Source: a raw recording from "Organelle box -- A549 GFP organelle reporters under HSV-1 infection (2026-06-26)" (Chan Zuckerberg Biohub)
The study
Live A549 human lung adenocarcinoma cells, each well carrying one GFP-tagged organelle marker, were left uninfected or given mCherry-tagged herpes simplex virus 1 (HSV-1) at MOI 3 and imaged on a spinning-disk confocal every 3 h.

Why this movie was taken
It is one of many fields in a survey of organelle reporters during infection (for this marker, 32 infected fields and 9 uninfected control fields). It was not chosen for what it shows and may be uneventful. This is an infected well. Top left: GFP-tagged H2BC21, a chromatin marker (maximum projection, which may not span the cells' whole depth). Top right: label-free phase, one plane. Bottom left: the virus's mCherry, which fills infected cells, one plane. Bottom right: Hoechst (DNA), one plane. Seven frames, at 0, 3, 6, 9, 12, 15 and 18 h after virus was added; 0.352 µm per pixel. Fluorescence is shown at fixed contrast with gamma 0.7; the brightest parts can saturate. Bleaching, drift and focus are uncorrected. Cells can move, divide or detach unseen between frames.

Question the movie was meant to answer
Do the chromatin marker, DNA stain, cell shape and viral mCherry signal change over 18 h after virus is added, and if so when and in which cells?

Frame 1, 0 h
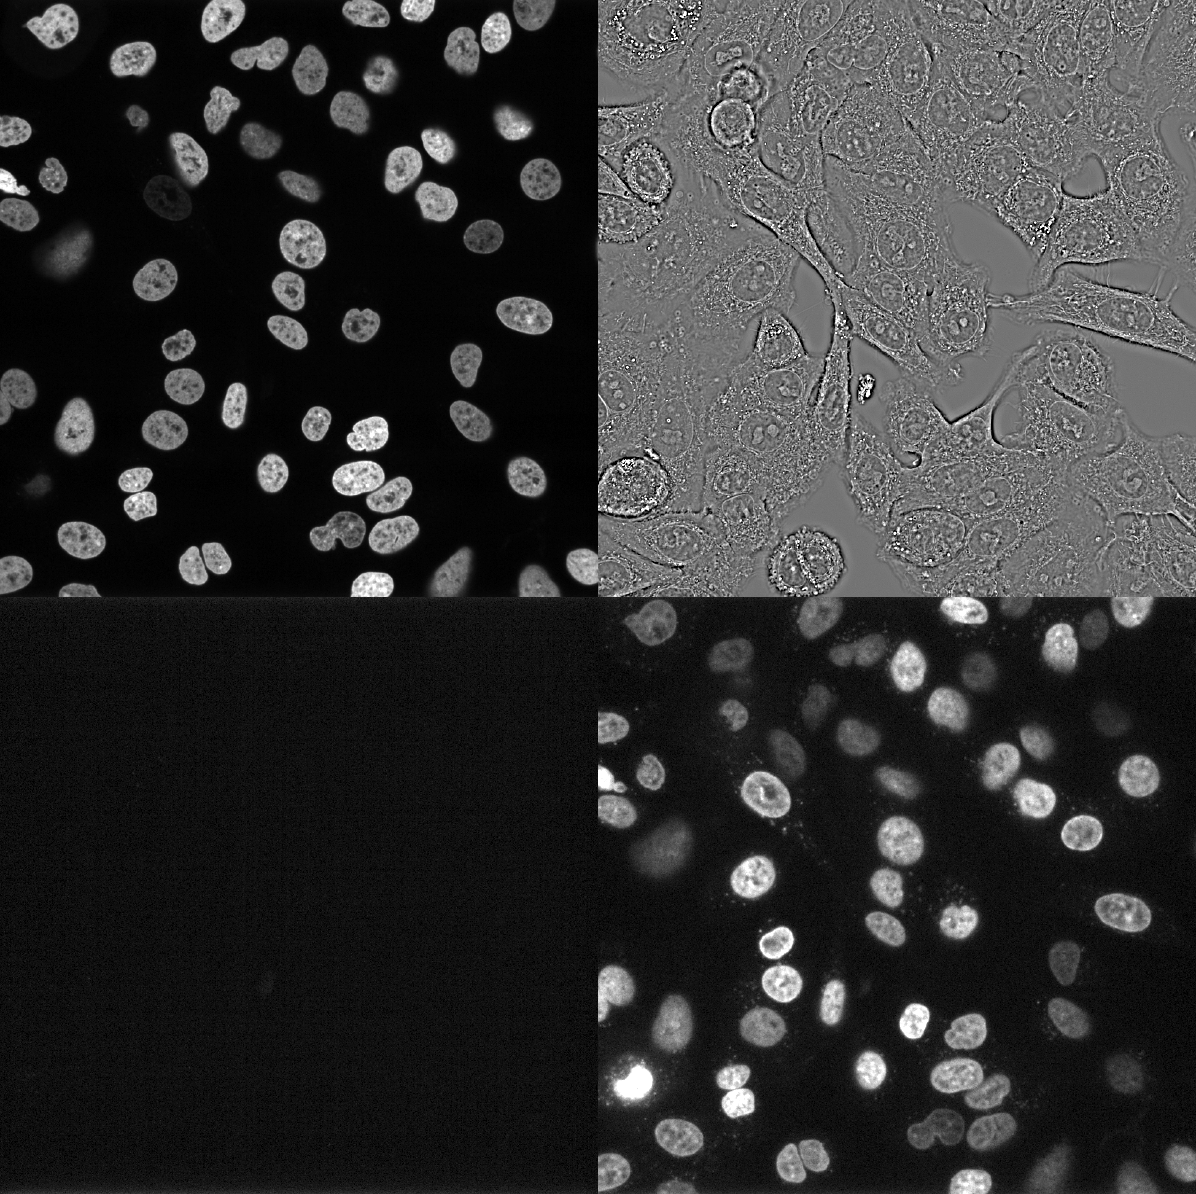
These A549 cells form a spread epithelial sheet with a few gaps, and each nucleus holds the chromatin that HSV-1 will have to contend with. H2BC21-GFP joins nucleosomes as a core histone, so it reports where histone-bound chromatin lies, while Hoechst reports DNA itself. From other work, HSV-1 capsids dock at nuclear pores and release their genomes inside. Viral transcription and replication then build compartments that push host chromatin toward the nuclear rim, and cells often round up later. The experiment asks whether and when that happens here, with mCherry reporting viral gene expression in each cell.

At 0 h the nuclei look like interphase nuclei: H2B and Hoechst are spread through the nucleoplasm in a fine mottle, with dark gaps that fit nucleoli, which phase also shows. No cell has clear mCherry above background, as expected before viral genes are expressed; this does not tell us which cells have taken up virus.

The population is already uneven. One nucleus in the upper left is rich in DNA but very poor in H2B-GFP, so reporter level varies between cells. Some nuclei are lobed or paired, including two inside one rounded cell, perhaps after a recent division. Another rounded cell, at lower left, has intensely Hoechst-bright DNA with little H2B-GFP. It may be dying, or it may simply hold more dye or DNA; brightness and rounding in one frame cannot decide. These are baseline features, too early to blame on infection.

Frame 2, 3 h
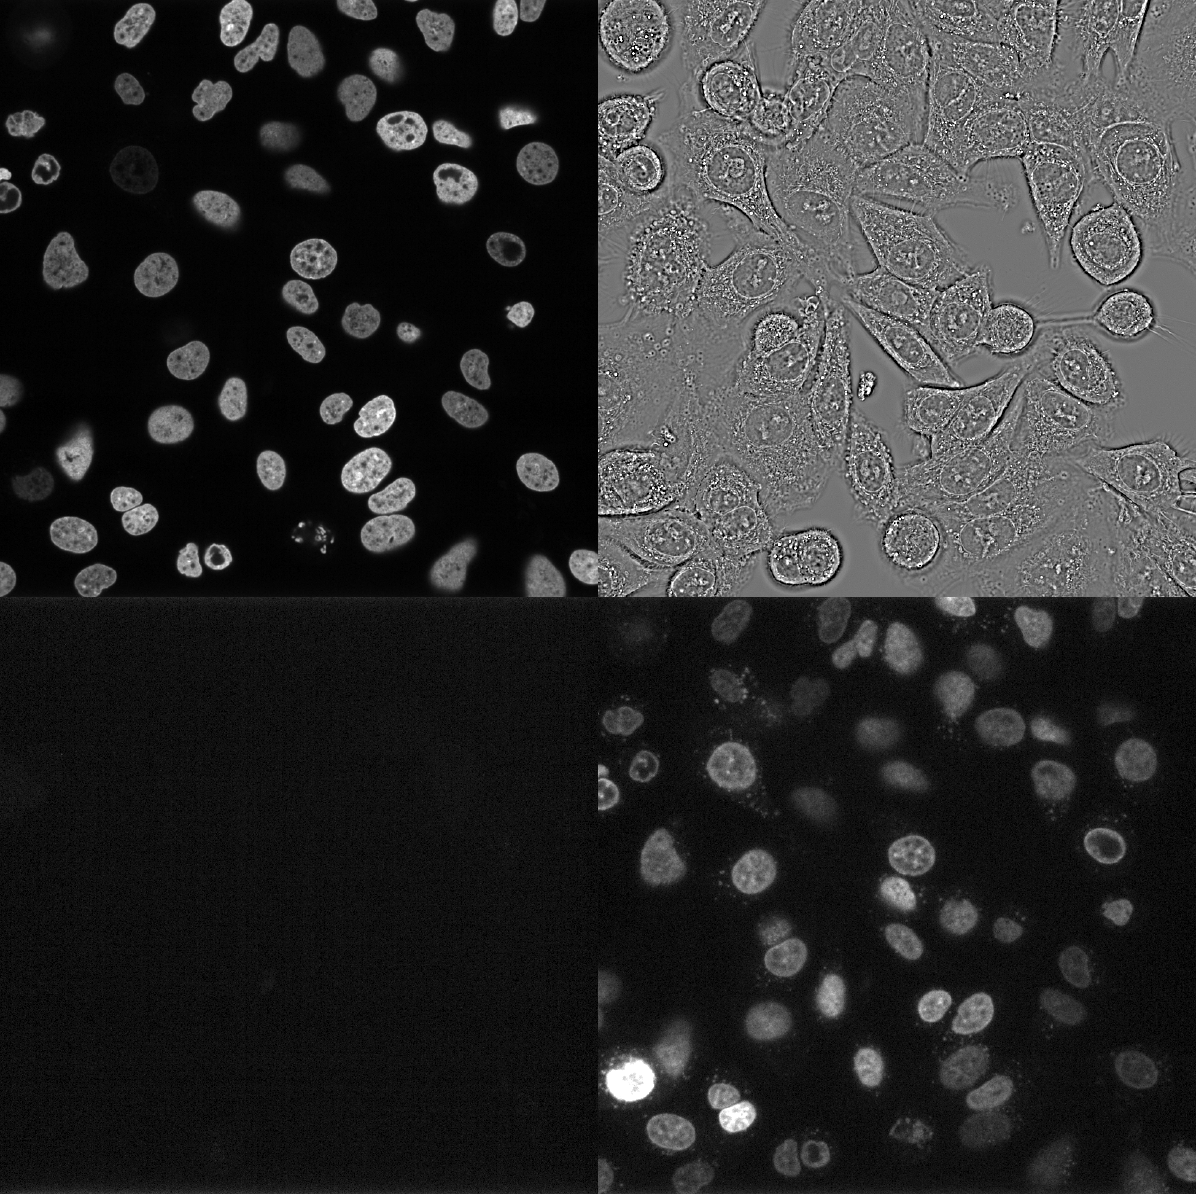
Chromatin is being rearranged in a minority of cells just as the first traces of viral mCherry appear. In a few nuclei, including one by the central gap, H2B now lies mainly at the rim around a dark interior. Hoechst shows the same hollow there, so DNA is displaced too, not only the reporter. Two nuclei further up have large H2B-free pockets, and one nucleus of the rounded binucleate cell at the bottom has opened as well. These cells and one at the left edge are already slightly above mCherry background, far too faint to see at normal contrast, while another small hollow nucleus at left is not clearly so. Early viral replication compartments would fit, though enlarged nucleoli or early cell death remain possible. Most nuclei keep their fine mottle.

Some cells are also losing their spread shape: the cell with the hollow nucleus by the gap has rounded. The long cell across the gap appears to have divided, because two small nuclei now sit in round cells joined by a thin bridge. The lobed nucleus near the bottom is replaced by scattered bright H2B clumps in a round cell, either dying or in abnormal mitosis. Hoechst has dimmed in most nuclei; uninfected fields dim too, so bleaching or dye loss explains at least part of this without DNA loss.

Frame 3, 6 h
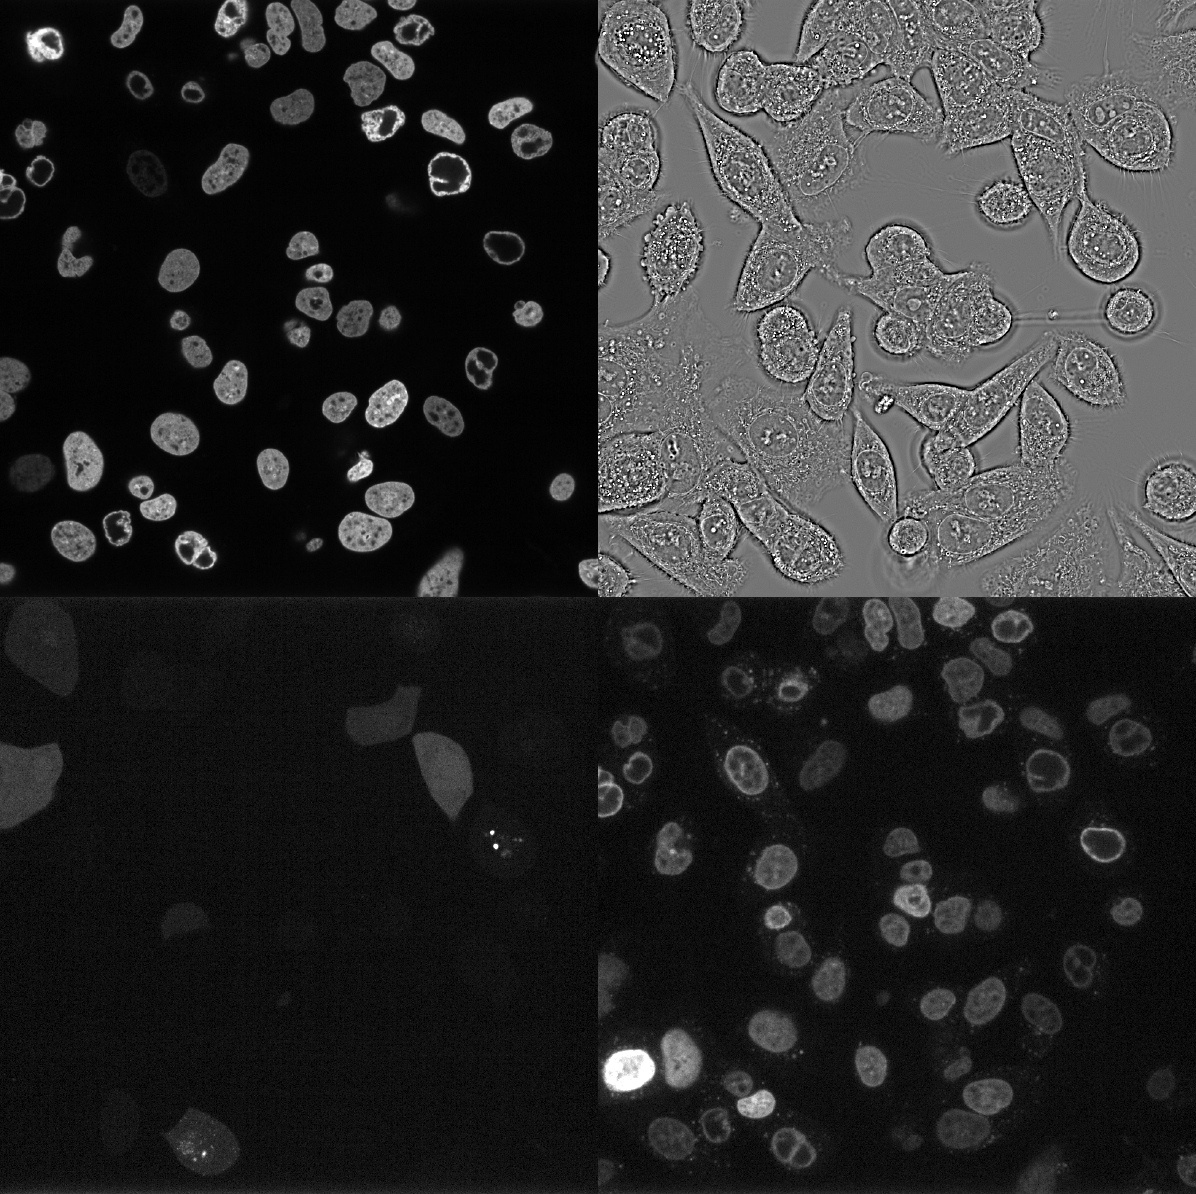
HSV-1 is now expressing its genes in a subset of cells, and these are mostly the cells whose chromatin is being pushed aside. About a fifth of nuclei are hollow, and nearly all of them lie in cells with mCherry above background. The two nuclei that had H2B-free pockets at 3 h now have H2B pushed into a thick, clumpy rim, one with a strand reaching inward, and both cells fill with mCherry. The hollow-nucleus cell by the gap is weakly positive with bright specks, and its chromatin is reduced to a thin shell. This favours replication compartments over enlarged nucleoli or early death at 3 h, although viral DNA itself is not labelled. Hoechst follows the same rims, so host DNA moves with its histones.

In a nucleus right of centre large pockets have newly opened while its cell's mCherry is barely distinguishable from background, so displacement can be obvious while the reporter is still very weak. Many nuclei remain mottled and mCherry-negative, probably uninfected or at an earlier stage.

The sheet is retracting too, from about 94% to 87% of the field since 0 h, with wider gaps and more rounded cells, including mCherry-negative ones. The bridged daughters remain connected. The cell that held scattered H2B clumps is still an intact round cell, with only small H2B bodies in the imaged depth, so its death is not shown.

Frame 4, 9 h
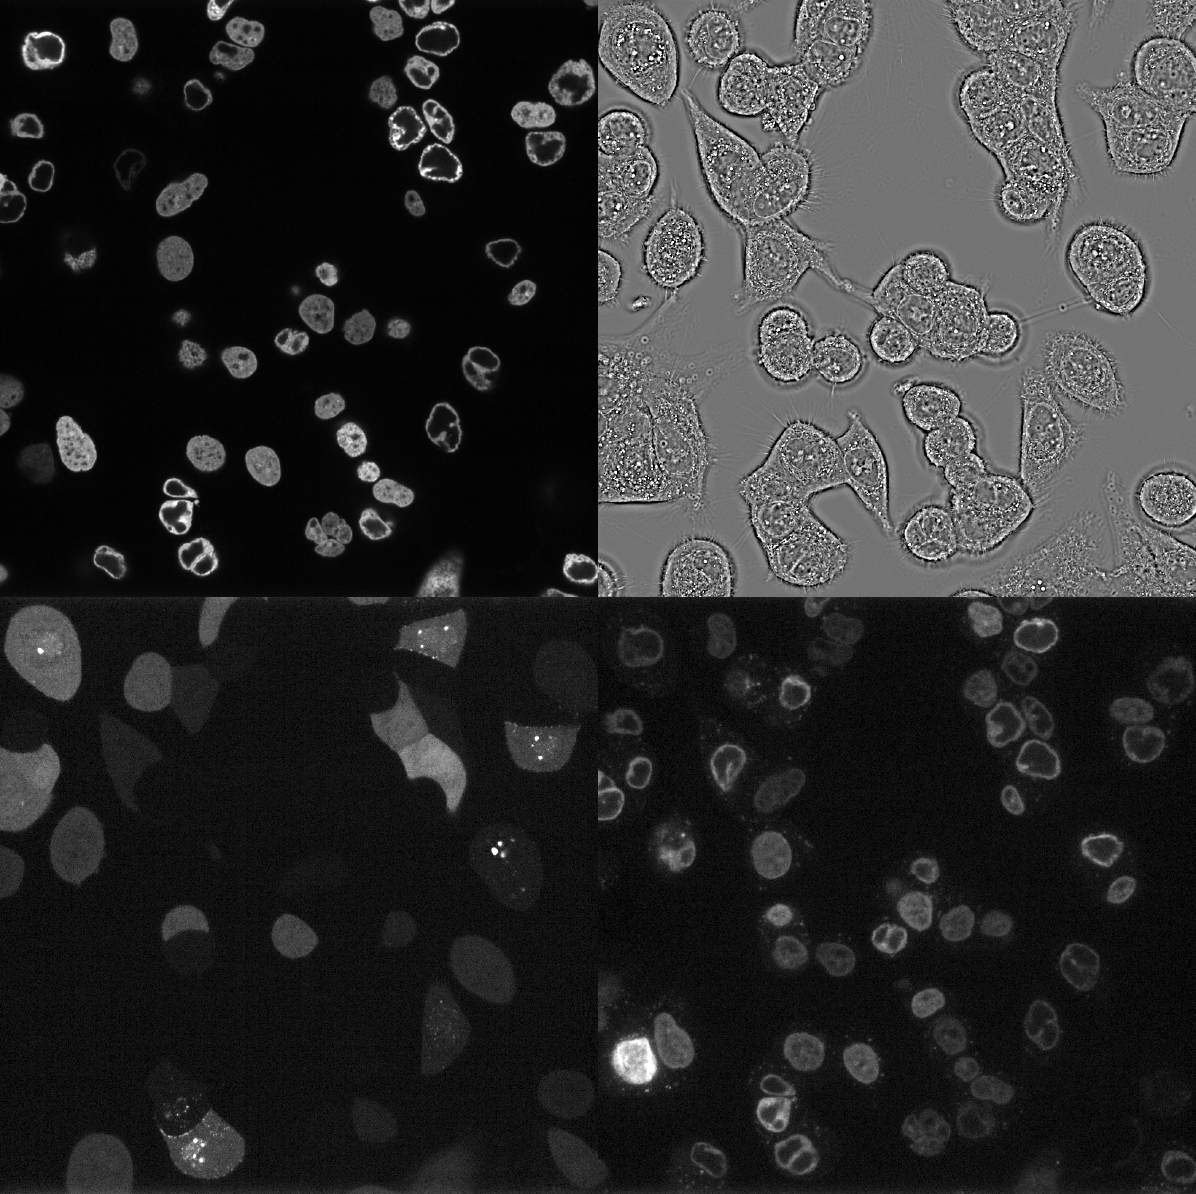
HSV-1 gene expression has spread to many more cells and risen in those already positive, and chromatin displacement has spread with it, to about 40% of nuclei. The nucleus right of centre that opened pockets when mCherry was barely detectable now sits in a clearly positive cell. The spindle-shaped cell below it went from mottled and negative to hollow with weak mCherry within 3 h. Two nuclei near the bottom also now show H2B rims, though their cell has only faint, speckled mCherry. The H2B-poor nucleus at upper left is hollow too, so displacement does not depend on reporter level. Every hollow nucleus now lies in a cell with some mCherry, but the order is not fixed: both bridged daughters are weakly positive while their nuclei stay mottled. Probably replication compartments are filling the hollow nuclei; the asynchrony suggests uneven entry or progression.

Several positive cells gain bright mCherry specks, perhaps viral protein accumulations or degradative compartments.

Rounding now separates the sheet into compact clusters, while some mottled, mCherry-negative cells at lower left stay spread. The rounded, mCherry-poor cell near the bottom now has a petal-like multilobed nucleus. It sits where the cell with scattered H2B clumps was, so that cell probably survived an abnormal mitosis and rebuilt its nucleus in lobes. One bridged daughter now presses against the hollow-nucleus cell, its thread still visible.

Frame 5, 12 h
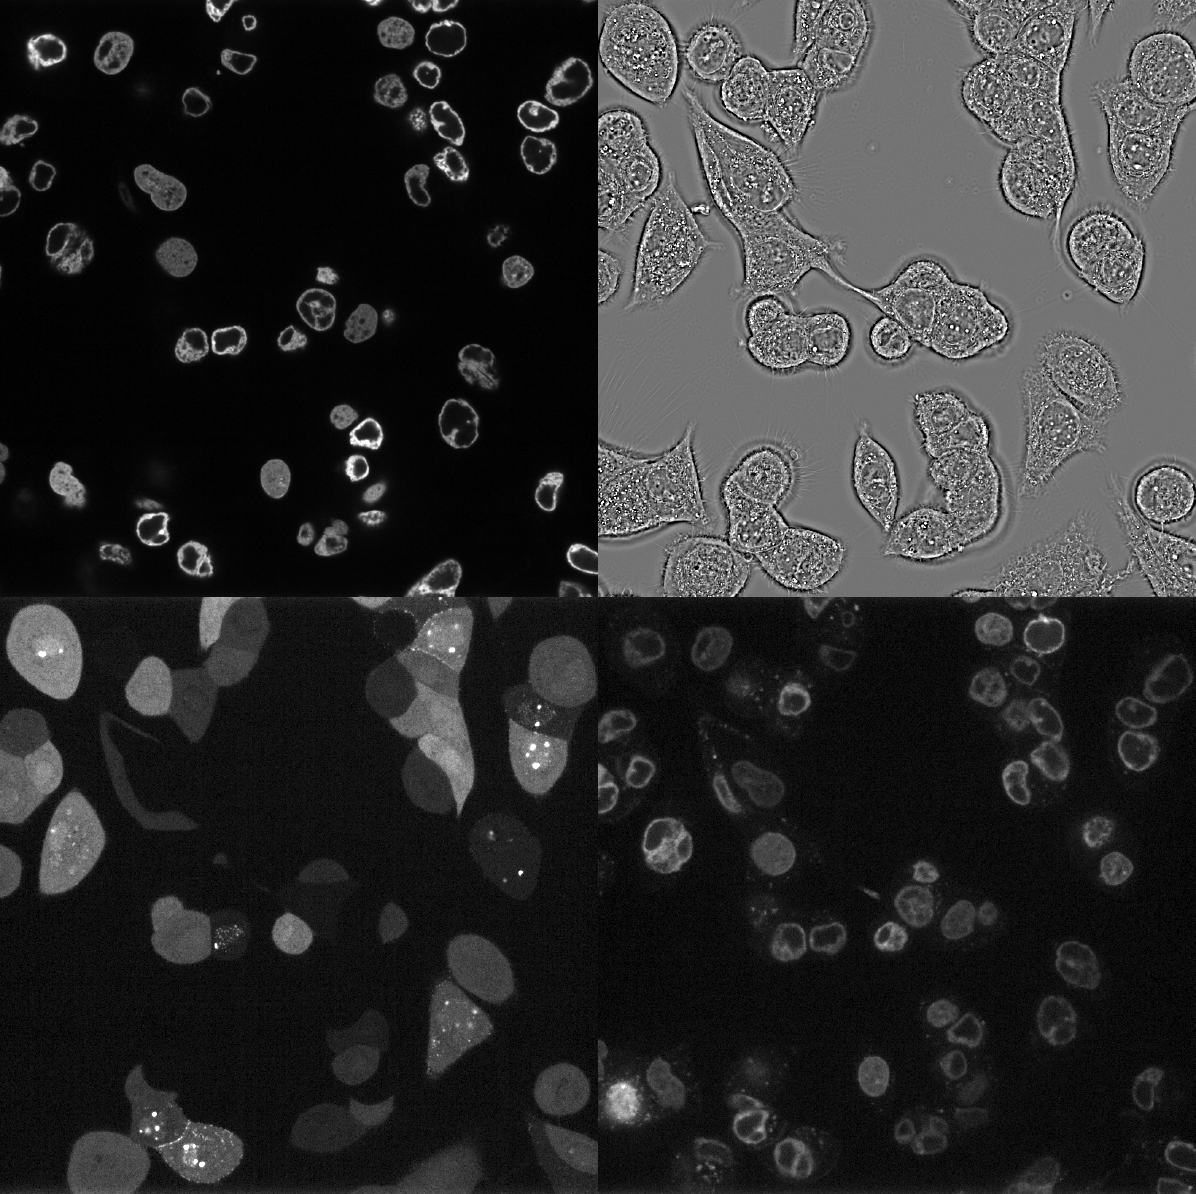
HSV-1 infection has now reached most of this field, and chromatin displacement keeps spreading, to about half of the nuclei. Nearly every cell in the upper right cluster expresses mCherry. Two neighbouring nuclei left of centre and two in the lower right-hand chain went from mottled to hollow within 3 h, with H2B and Hoechst both at the rim, probably around growing replication compartments. The central large nucleus also opens, its H2B at the rim and in a central clump joined by strands, while mCherry in its cell is only a trace. mCherry in the chain is still weak, so chromatin displacement does not scale with reporter level. The multilobed nucleus has separated into fewer lobes, one with a darkened interior, and its cell is now weakly positive.

The earliest hollow nucleus, by the gap, now shows only a small clumpy H2B patch while its cell's diffuse mCherry stays low. Hoechst fills a larger clumpy area, so part of the apparent shrinkage may be a nucleus leaving the imaged depth; a failing cell is possible. The daughters' thread is no longer visible.

Rounding is not irreversible: one positive oval cell at left has spread into a triangle despite its compartmented nucleus. The H2B-poor cell is now a thin crescent beside a mottled, mCherry-negative neighbour. A few such negative cells persist, either uninfected or delayed.

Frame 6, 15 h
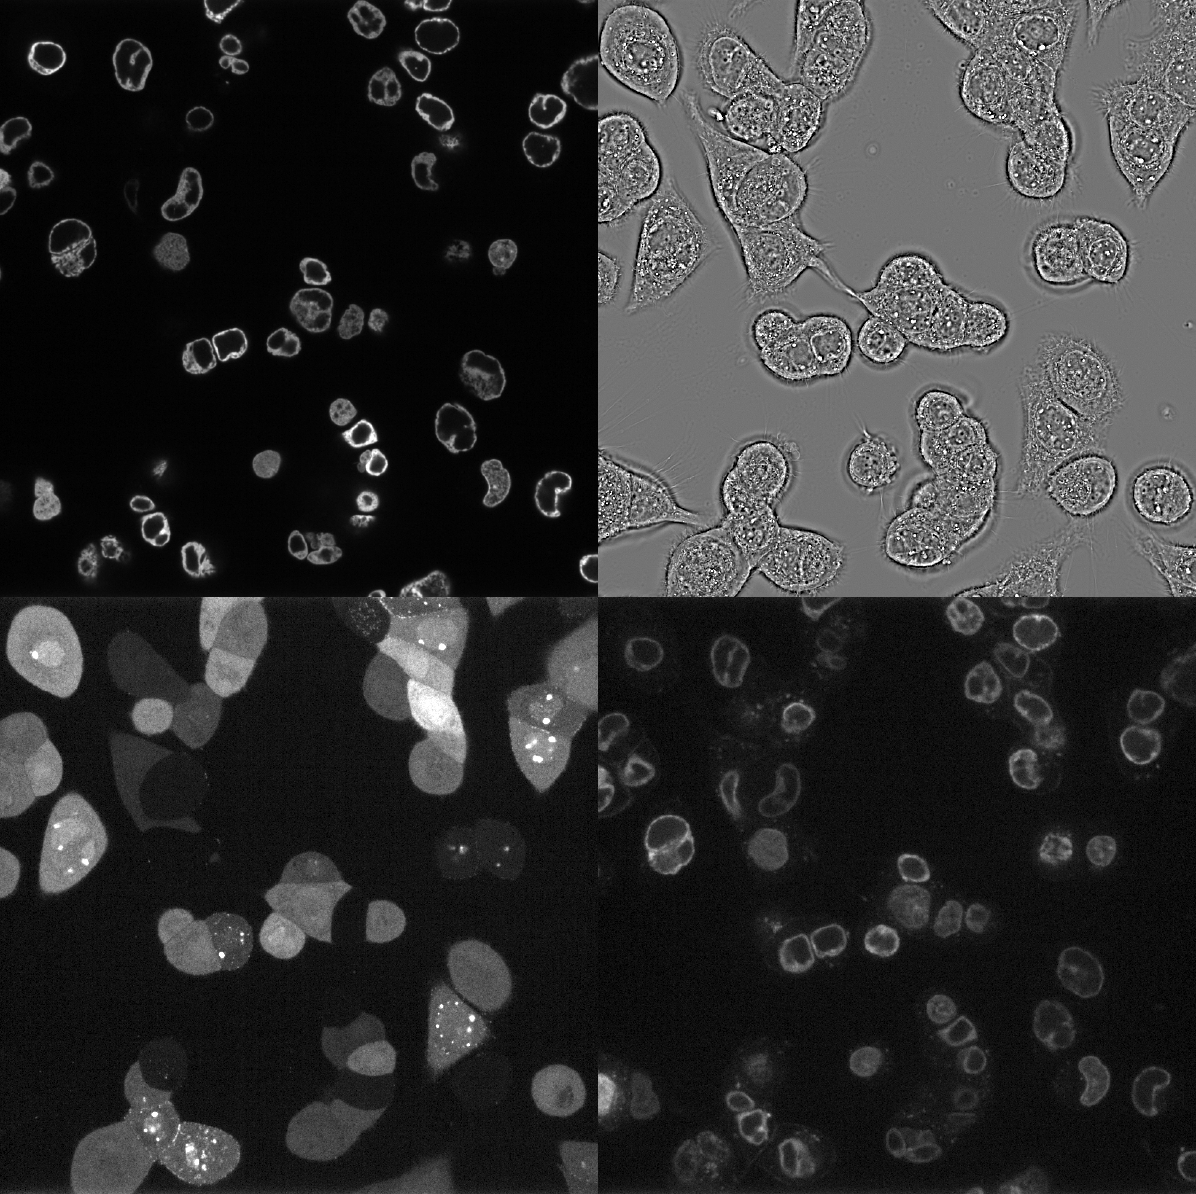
Late-responding cells are now entering the same sequence, while viral gene expression climbs in cells already infected. In the upper right cluster, the last two mottled nuclei have opened H2B-poor pockets, and one neighbour has become the field's brightest mCherry cell. The central large-nucleus cell, whose chromatin had already opened, rises from a trace of mCherry to a clear signal, and H2B now runs between several pockets inside its rim.

At upper left, the long lobed nucleus beside the H2B-poor crescent cell has bent and gained an H2B rim. Its cell, at background 3 h ago, is now just above it, so displacement and detectable expression begin within the same interval here and their order cannot be told. Another cell nearby turns weakly positive with a hollow nucleus, yet elongates rather than rounds.

Conversely, the lower central spindle cell rounds up while its nucleus stays mottled and mCherry-negative, so rounding alone is a poor infection marker in a single cell. The cell by the gap still has clumped chromatin and little diffuse mCherry, fitting weak or stalled expression. The daughter beside it is weakly positive too, with specks, but its nucleus stays mottled, so reporter expression does not always come with displacement.

